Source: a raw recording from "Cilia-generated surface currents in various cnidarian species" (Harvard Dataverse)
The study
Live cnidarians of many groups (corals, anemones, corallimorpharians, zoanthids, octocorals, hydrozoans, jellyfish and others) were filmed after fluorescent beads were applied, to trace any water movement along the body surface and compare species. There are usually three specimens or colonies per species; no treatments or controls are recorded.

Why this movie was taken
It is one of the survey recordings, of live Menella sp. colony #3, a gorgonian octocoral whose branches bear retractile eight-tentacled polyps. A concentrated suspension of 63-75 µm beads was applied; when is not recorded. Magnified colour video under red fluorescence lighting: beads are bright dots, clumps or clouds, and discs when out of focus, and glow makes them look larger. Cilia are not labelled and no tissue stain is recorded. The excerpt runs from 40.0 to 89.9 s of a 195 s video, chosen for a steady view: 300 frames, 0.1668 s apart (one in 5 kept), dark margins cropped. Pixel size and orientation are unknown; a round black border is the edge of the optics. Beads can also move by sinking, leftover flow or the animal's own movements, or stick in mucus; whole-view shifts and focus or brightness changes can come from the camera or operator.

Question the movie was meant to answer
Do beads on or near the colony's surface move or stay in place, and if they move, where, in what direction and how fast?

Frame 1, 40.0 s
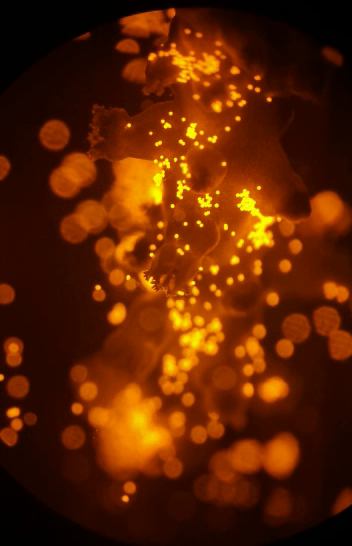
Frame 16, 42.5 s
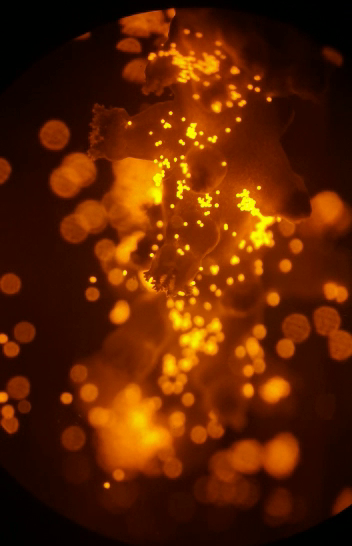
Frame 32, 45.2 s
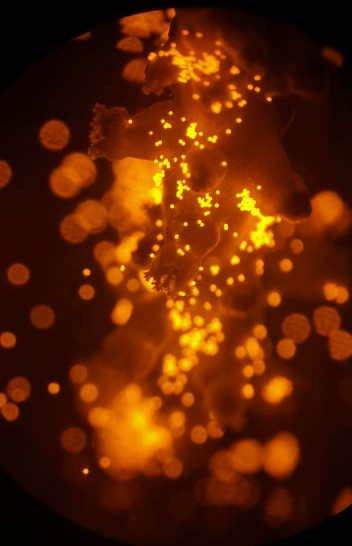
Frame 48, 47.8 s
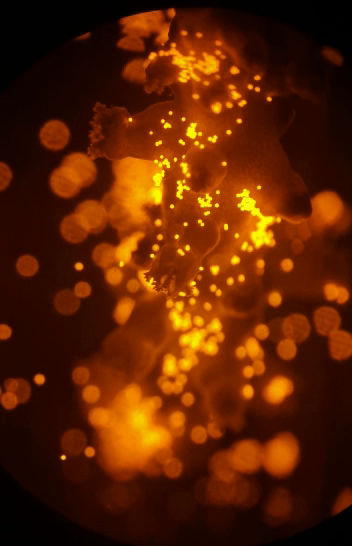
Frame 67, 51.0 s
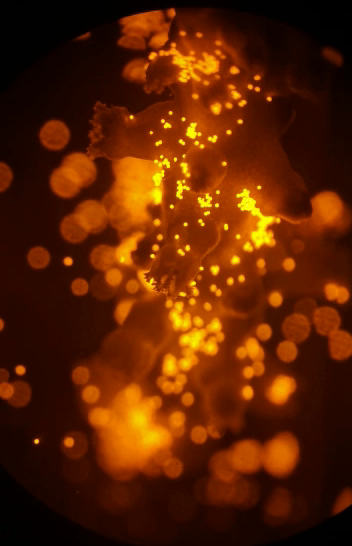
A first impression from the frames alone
One bead flows outward, stalls and then returns toward the colony as it defocuses. Seen in the close-ups: this bead drifts outward and slightly along the branch from 40 s and nearly stops at about 51-55 s. It then moves back inward, faster, from about 57 to 68 s, and is lost among the resting discs beside the lower toothed polyp. Its disc becomes broader and fainter over this path, so it is probably changing depth. The notes inferred opposing layers from different beads. Here a single bead apparently passes from the outward layer to the inward one. Inference: it either sank through a sheared current or followed an overturning cell. An overturning cell would carry water and food past the polyps repeatedly, whereas sinking would only deliver particles once.

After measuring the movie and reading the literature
Bead drifts out, stops, returns beside sea fan
Beside a sea-fan branch one tracer bead really does drift away, stop and come back while blurring; the likeliest but untested reason is that it sinks from water moving one way into deeper water moving the other way, without the animal pumping anything.

What could not be tested comes first. These files hold no depth scale, no dish without an animal and no dead colony, so the cause is inferred.

The observation itself is sound. One bead near the lower toothed polyp was followed on one continuous fit for 146 frames: out from x=99 to 78.6, turning at about 53 s, and back to x=98 by 64 s. Its disc widened from 6.4 to 10.2 px and dimmed near the colony. Neither the excerpting nor the projection makes this: steps between fitted frames are at most 1.2 px, resting discs keep their size, and the view is steady. Projection does hide depth, and coloured maximum pictures were used only to find candidates. The 50-s window hides what the bead did before and after, so a later loop cannot be excluded.

The likeliest reading is that the bead sinks from water moving one way into deeper water moving the other. In 8 of 12 simultaneous neighbouring pairs in this movie the two beads moved oppositely, and in 9 of 12 the broader disc moved more to image-right. These pairs share beads. The beads are denser than seawater. In colony #2 one bead, fitted through best focus, reverses as it blurs, and a second does so on linked tracks. Colony #1 gave no tracked reversal.

Sharp tracks went image-left in 21 of 23 over three movies, and on both flanks of colony #1. Motion that is outward on one side and inward on the other does not point to a pump centred on each colony, provided the camera was oriented alike.

Much counts against a tidy account. Broad tracks went right in only 12 of 25; all 6 in colony #1 went left, although discs cut by the frame edge could not be counted there. Three main pairs and the one colony #1 pair disagree. Of 48 moving tracks, 26 discs grew and 20 shrank, and I could not tell whether the shrinking ones were sinking towards focus or rising to it. The target's widening slowed, and late deep discs moved left. Vertical circulation or a change of flow with time therefore remains possible, though no closed loop was seen.

The nearest paper is the source itself, PMC13111671, which reports no surface currents in Menella; I found no passage on off-surface reversals. What is left is a modest caution about this assay: in these colonies (1 bead here, 2 in colony #2) tracks off the surface can turn back. That needs no pumping by the animal, and none is shown.

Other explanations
1) Overturning (vertical circulation), about 22%: roughly 15% dish-scale or thermal, 7% animal-centred. For: 20 of 48 moving discs shrink, target growth slows, and flank beads sharpen while moving out (5.9 to 3.4, 5.5 to 4.5 px), which is rising if they lie below focus. The rim-profile test for side of focus was inconclusive. Against: 0 closed loops seen; colony #1 sharp tracks cross in one image direction on both flanks (7/7), and colony #2 has the opposite sense relative to the animal.
2) Flow reversed in time at one depth, about 12% as main cause. For: late deep discs reverse sense. Against: opposing motion coexists before and after the target's turn.
3) Identity swap, focus drift, camera shift: <1% for this bead.
4) Surface cilia: counted within the 7% above; the source finds no surface currents in Menella.

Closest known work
Nearest: PMC13111671 (opened, passages; source paper): same dataset, reports Menella as lacking surface currents; it does not, in passages read, describe off-surface drift or reversal. PMC13319206 (opened, passages): cilia-driven vortices beside black coral polyps by micro-PIV; recirculating, but a ciliated hexacoral. PMC7200650 (opened, passages): 200-500 um ciliary vortices in Porites, absent when cilia are arrested; no such control here. What is left as new: only the measured record of 1 bead here and 2 in colony #2 reversing off the surface, a detail about the assay.

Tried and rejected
Rim-profile test for side of focus: overlapping values, inconclusive. A depth-only flow law holding in all movies: rejected, broad tracks go right in only 12 of 25. Radius against vx: rho 0.52 (p 0.008, n 25) main, 0.73 (p 0.016, n 10) colony #2, -0.02 (p 0.96, n 13) colony #1. Following large edge-cut discs by their left edge: in colony #2 four large discs' left edges move right (6.2-10.4 px/s); in colony #1 one does clearly (3.9) and others are confounded by disc growth and irregular shapes, so it does not rescue the colony #1 count. Tracks that jumped between discs (target after frame 151, bead A after frame 105, 'bigflank', 'pair32b', 'e4') were not used.

